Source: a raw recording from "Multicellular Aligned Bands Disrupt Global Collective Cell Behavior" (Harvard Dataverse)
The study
The authors confine primary pig aortic valve interstitial cells to circular collagen islands, nominally 400 µm across, microcontact-printed on soft (~20 kPa) polyacrylamide gels, and study how the cells organise and behave as a group.

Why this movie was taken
It is one of many islands imaged about daily, here from the set with calcium depleted by 1 mM EDTA from 48 h after seeding to the end; other islands received it from 24 h. EDTA binds calcium, which cadherin cell-cell junctions need. The addition is inferred to come just after frame 1, so frame 1 would be before treatment. Grey is 20x phase contrast, with no fluorescent marker; 0.70 µm per pixel, field 694 µm. There are only three frames at one stage position: culture day 2 (0.0 h), day 3 (23.2 h) and day 4 (46.9 h). Single cells cannot be followed between frames. Focus, contrast and position vary between visits, and frames are not registered. Images were binned 2x2 and evened for illumination, then given one fixed contrast. There is no untreated island in the frame for comparison.

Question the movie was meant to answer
Does the arrangement of cells on the island change over the two days after calcium depletion begins, and if so how?

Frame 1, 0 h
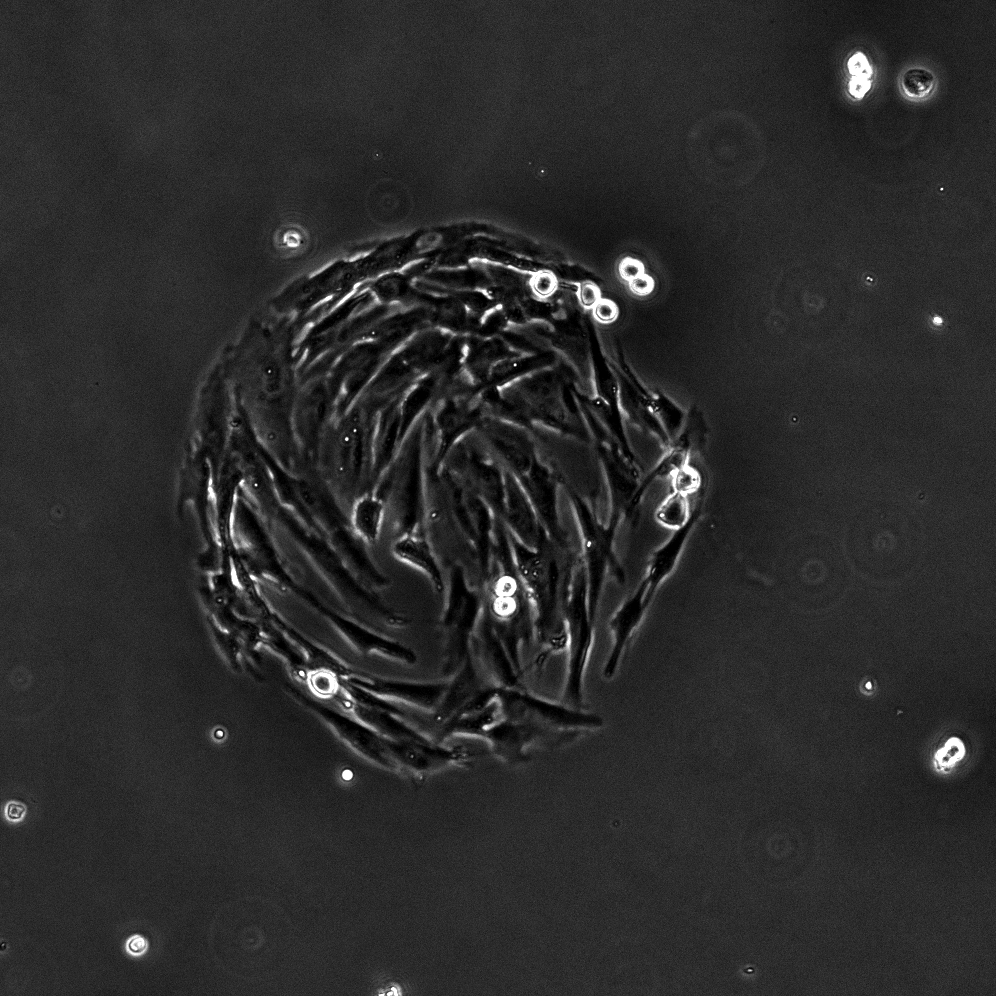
Aortic valve interstitial cells are the fibroblast-like cells that build and maintain the valve leaflet's matrix. Here they grip printed collagen, probably through integrins, and pull on the soft gel with actomyosin, while the bare gel around the island gives them little to hold. In other confined spindle-cell cultures, cells line up with their neighbours and with the boundary, and a circle cannot be filled that way without defects: on discs, experiments found two half-turn defects, points around which the files fold back (PMC8767198). Cadherin junctions, which need calcium, can carry tension from cell to cell; integrins also need divalent cations, so EDTA may weaken matrix grip as well. The experiment asks whether the group's arrangement survives that loss.

Before the inferred EDTA addition, the cells already form a spread, ordered but incomplete layer. Elongated cells follow much of the rim, while interior cells sweep in curved, locally parallel files. The sweep looks like a swirl, but the files fold around two main points, one about 50 µm from the island's centre and one about 105 µm out beside an open wedge, so the cells probably already hold the paired-defect pattern in a strongly curved form. One frame cannot show whether they are rotating. Bare collagen remains between cells in the interior and along part of the edge, so neighbour contact is uneven. The phase-bright rounded cells and doublets on the island could be dividing or loosely attached; similar doublets sit on the non-adhesive gel, so shape alone does not establish division.

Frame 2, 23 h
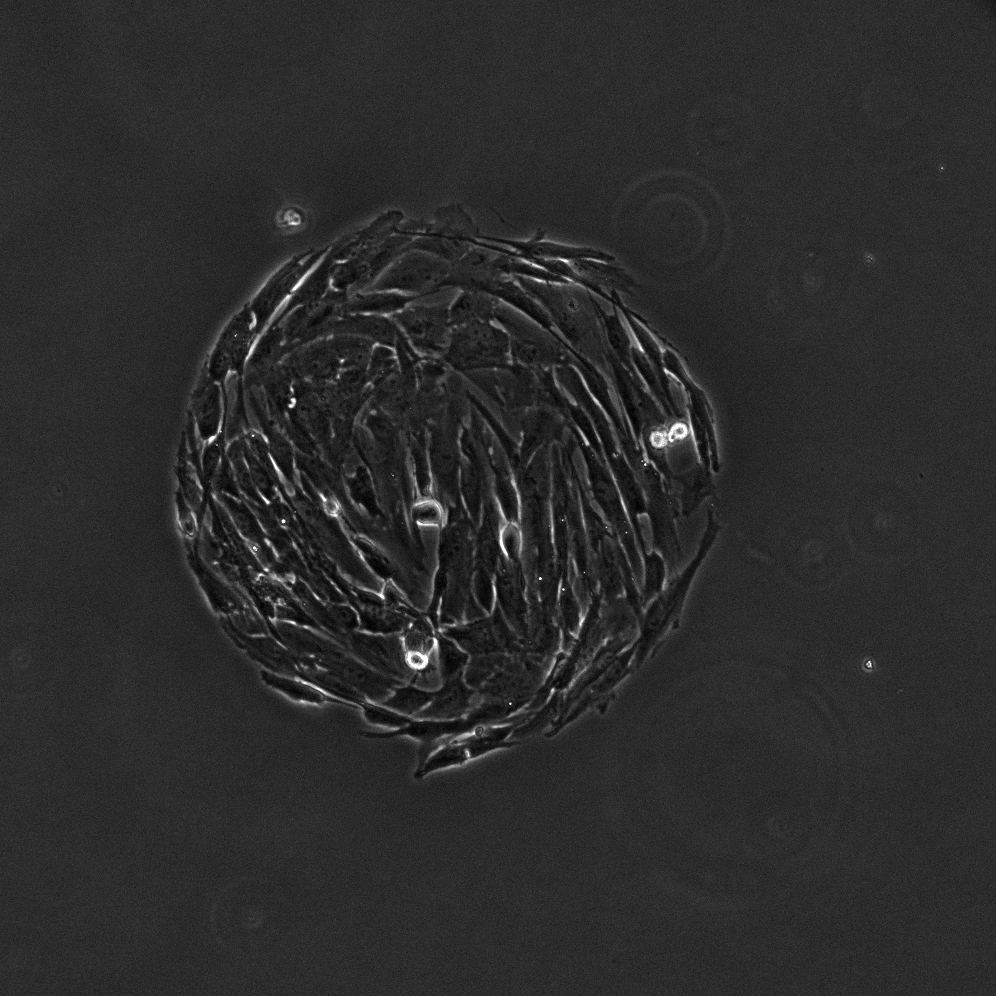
The cells have filled in and tightened the layer rather than coming apart about a day into the inferred calcium depletion. Much of the bare collagen in the lower interior and along the lower-right margin is now covered, and elongated cells wrap most of the rim. Division, spreading and migration could each contribute; daily frames cannot separate them. Narrow gaps remain, including a wedge between converging files.

The curved interior has straightened into long, nearly parallel files bounded by curved cells, arching across the upper interior and converging toward the lower rim. The two points around which the files fold now lie roughly 220 µm apart, against about 150 µm a day earlier, so cells across the middle share one direction more closely. This fits the two separated defects found in spindle cells on discs; extra weak defects near the lower point make its exact place uncertain.

Most cells remain flat and attached, so matrix grip has not failed broadly. In patterned rat embryonic fibroblasts, EGTA weakened cadherin contacts without changing traction on the substrate, and boundary cells then lay more circumferentially than inner cells (PMC8478414), so alignment along a rim need not depend on strong junctions. Typical medium contains more than 1 mM calcium, so chelation may also be partial. Junction state is not visible. Most loose rounded cells are gone, probably washed away or, on the island, possibly respread.

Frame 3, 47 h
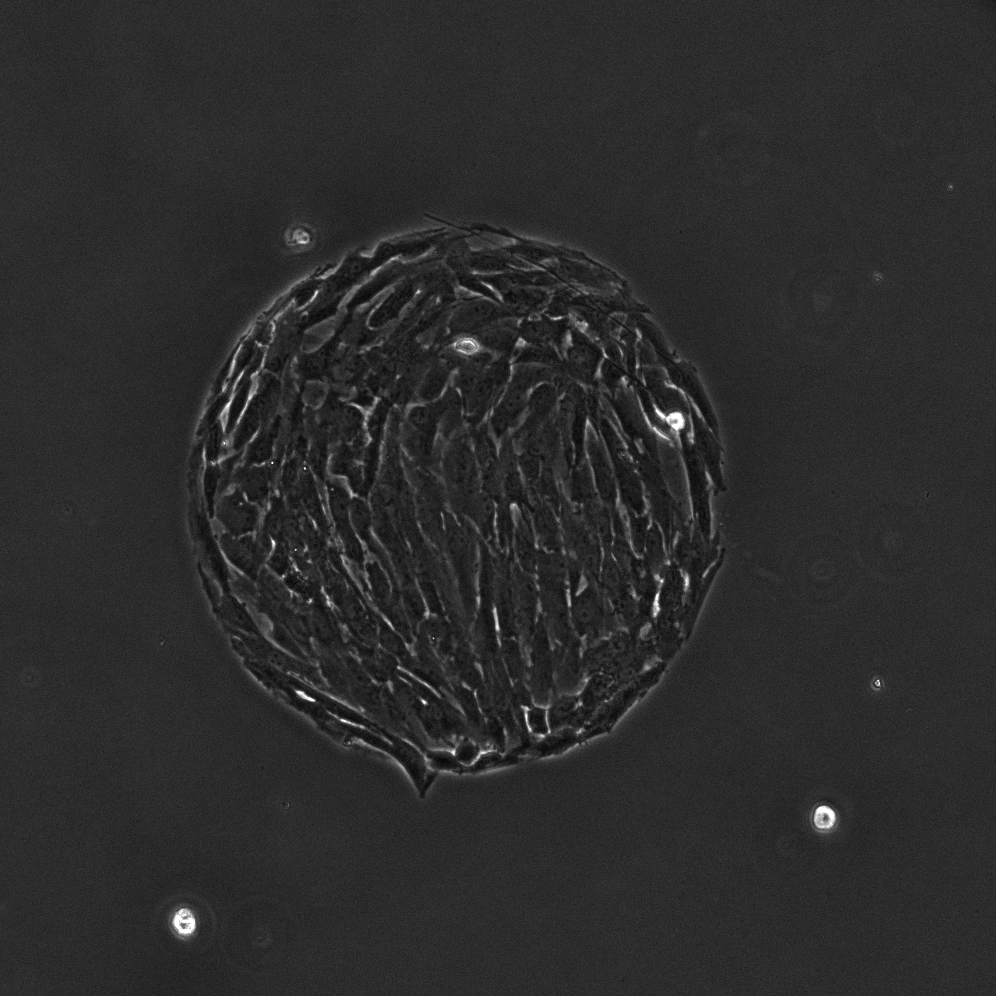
The island's cells have closed into a nearly continuous sheet while keeping the alignment they had a day earlier. The wedge between converging files and the open patch near the lower rim are now mostly filled, though a bare slit remains just inside the rim on the right, beside a rounded cell. Long files run almost in parallel from the upper interior to the lower margin, where they meet rim-hugging cells. How closely the central files share one direction has barely changed since 23 h, but the lower convergence has moved out almost to the rim, so the two main folding points now lie roughly 275 µm apart. This supports a pair of alignment defects near opposite poles, though the upper arch is blurred and cells in the upper left look more polygonal and less ordered.

Proliferation and spreading probably packed the layer, with crowding and the collagen boundary steering cell shape. A pointed cell tip persists at the lower rim, suggesting local tension or an anchor there.

Two days after the inferred EDTA addition, neither dispersal nor widespread rounding is evident. Order therefore survived this treatment, but without junction labels or an untreated island, the movie cannot show whether cadherins were lost or whether EDTA altered the pattern.

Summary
Aortic valve interstitial cells grip the collagen island, pull on the soft gel and align with their neighbours and the boundary. At 0 h, inferred to precede EDTA, elongated cells formed an incomplete layer: interior files curved like a swirl but folded around two main points about 150 µm apart, elongated cells lay along much of the rim, and bare collagen showed between them. By 23 h the cells had covered most of the open collagen, and the interior had straightened into long, nearly parallel files inside a rim of curved cells, with the folding points about 220 µm apart and some gaps left. By 47 h they formed a nearly continuous sheet, with files running from the upper interior toward the lower rim, folding points about 275 µm apart and a less ordered patch at the upper left. Most cells stayed flat and attached, so grip on the matrix did not fail broadly. Division, spreading and migration probably all helped fill the island. Crowding and rim guidance could hold alignment even if cadherins weakened, but junction state and forces were not measured.

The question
The arrangement did change. The 0 h frame shows a gappy, strongly curved layer; the 23 h frame shows filling and straighter interior files; the 47 h frame shows a denser sheet with a rim band and files converging near the lower edge. Alignment was therefore reorganised rather than lost, and the cells did not disperse. The main gain in shared direction across the interior came before 23 h, rising from about 0.5 to 0.8 on a scale where 1 is fully parallel, and then held. The two-pole pattern was probably already there before EDTA and opened out, rather than replacing a single swirl; exact defect positions are approximate where gaps and the rim disturb the files. The movie cannot say whether EDTA caused, slowed or failed to affect the change: ordinary growth could produce the same sequence, there is no untreated island here, and calcium and cadherins were not measured. Companion islands bear on this. Three others treated from 48 h also filled or stayed filled with aligned files, but two treated from 24 h at the same dose thinned by day 4 to separated spindle cells, which still kept much of their rim alignment. EDTA may therefore matter more to a younger, sparser layer, although those islands, labelled with a different well code, also began sparser and timing cannot be separated from density or well.

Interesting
1. Cells at the lower rim end in a point at 23 and 47 h, at nearly the same place relative to a fixed particle beside the island, and at 47 h the adjoining edge curves inward. A smaller point already stands within a few micrometres of that place at 0 h, before the inferred EDTA addition. This could be a tension-bearing anchor or a spur in the collagen print. Persistence is fairly certain, the cause is not; traction microscopy and labelled collagen would separate them.

2. Rim cells leave a break on the right side at 23 and 47 h, where at 0 h rounded cells sat on the rim and bare collagen lay just inside it. It could be missing collagen or an alignment defect. Confidence is moderate; image the print and repeat across islands.

3. Thin, straight strands run along or across the upper rim at 23 h and more clearly at 47 h, cutting across curved cells. A similar strand crosses cells in another island treated from 48 h, so this is not unique to one island. They could be stretched cell processes, deposited matrix or stray fibres. Confidence in their nature is low; membrane, actin and fibronectin staining would tell.

